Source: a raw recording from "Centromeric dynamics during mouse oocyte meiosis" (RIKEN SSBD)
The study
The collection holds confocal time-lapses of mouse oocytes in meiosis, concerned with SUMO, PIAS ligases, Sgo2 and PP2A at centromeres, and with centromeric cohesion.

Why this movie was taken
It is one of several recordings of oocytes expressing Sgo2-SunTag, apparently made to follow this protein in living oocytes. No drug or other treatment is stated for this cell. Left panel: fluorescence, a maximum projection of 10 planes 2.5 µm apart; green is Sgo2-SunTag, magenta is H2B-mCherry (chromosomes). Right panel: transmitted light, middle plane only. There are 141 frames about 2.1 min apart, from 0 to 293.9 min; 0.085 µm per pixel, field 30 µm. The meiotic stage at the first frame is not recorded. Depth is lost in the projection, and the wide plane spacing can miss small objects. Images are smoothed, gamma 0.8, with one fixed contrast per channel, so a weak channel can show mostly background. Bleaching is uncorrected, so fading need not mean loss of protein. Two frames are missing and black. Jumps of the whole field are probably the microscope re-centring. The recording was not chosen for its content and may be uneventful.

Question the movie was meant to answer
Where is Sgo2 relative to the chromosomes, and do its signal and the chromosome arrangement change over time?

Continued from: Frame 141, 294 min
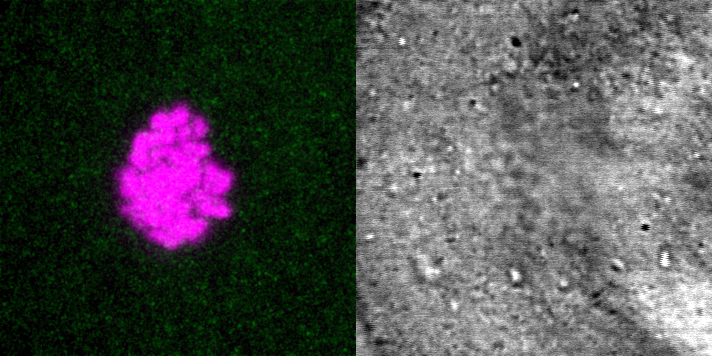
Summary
Tension on the meiosis I spindle comes from microtubules pulling homologous centromeres toward opposite poles while arm cohesin holds each bivalent together. From 0 to about 235 min this oocyte kept its bivalents intact, repeatedly aligning them (97, 126 and 170 min) and losing that order, partly perhaps through spindle turning. Single bivalents left the plate and returned. Sgo2 sat in small foci, many capping chromosome tips on both faces of the plate, as expected for centromeres. Its chromosome-associated signal was steady for the first hour, rose to about 1.7 times the starting level between about 65 and 155 min, then stayed there.

At 239–244 min the bivalents broke into many short, often two-lobed bodies, about thirty being distinguishable by 248 min. This is probably anaphase I after separase cut arm cohesin. Sgo2 faded over the same minutes. One group of chromosomes then left the imaged depth, total H2B fell to about half, and by 262 min about twenty bodies formed a rosette, probably one homologue set. It packed into a tight cluster by 273 min and loosened slightly from about 280 min. Polar body extrusion was not resolved, and a meiosis II plate was not seen.

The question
The movie answers it partly. Location is fairly clear: Sgo2 forms foci at chromosome tips, often on both faces of the plate (55, 120 and 170 min), although without a kinetochore marker its centromeric position is inferred. Change over time is also visible: Sgo2 rises between about 65 and 155 min, holds until 235 min, starts to fall by 237 min, just before the bivalents visibly part, and is undetectable from 248 to 294 min. The diffuse background also roughly doubles by 155 min, so the rise may partly reflect accumulating reporter. The chromosomes go from an unsettled band to plates, separated bodies and a cluster. The pole-to-pole separation itself was not resolved, and a weak remaining Sgo2 pool could be missed. One untreated cell gives no test of SUMO, PIAS or PP2A.

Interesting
1. Sgo2 builds up before anaphase and disappears as homologues separate, though sister centromeres should still need protection. Both fit endogenous mouse Sgo2, which increases during prometaphase I, is mostly displaced at meiosis I exit and is recruited again toward metaphase II [PMC12436617]. Two other oocytes of this set (L16, L18) also lose their foci within a few minutes of parting, and in L16 foci return roughly 85 min later; this movie ends about 55 min after parting. I am confident of the drop, less of its cause. Image Sgo2, Rec8 and PP2A together with finer depth sampling for two hours longer; block the proteasome after anaphase onset to test degradation.

2. Near-plates form and dissolve for over two hours before anaphase, probably through unstable attachments. Confidence is moderate because turning mimics disorder. Track kinetochores and spindle poles in 3D, and test whether altering Aurora B/C activity changes how often bivalents leave the plate.

3. Chromatin thins transiently behind some Sgo2-capped tips (29, 109 and 195 min), suggesting pericentromeric DNA stretches under load. Confidence is low to moderate because bivalents overlap. Label major satellite DNA and kinetochores, then briefly depolymerise microtubules: the extensions should recoil.

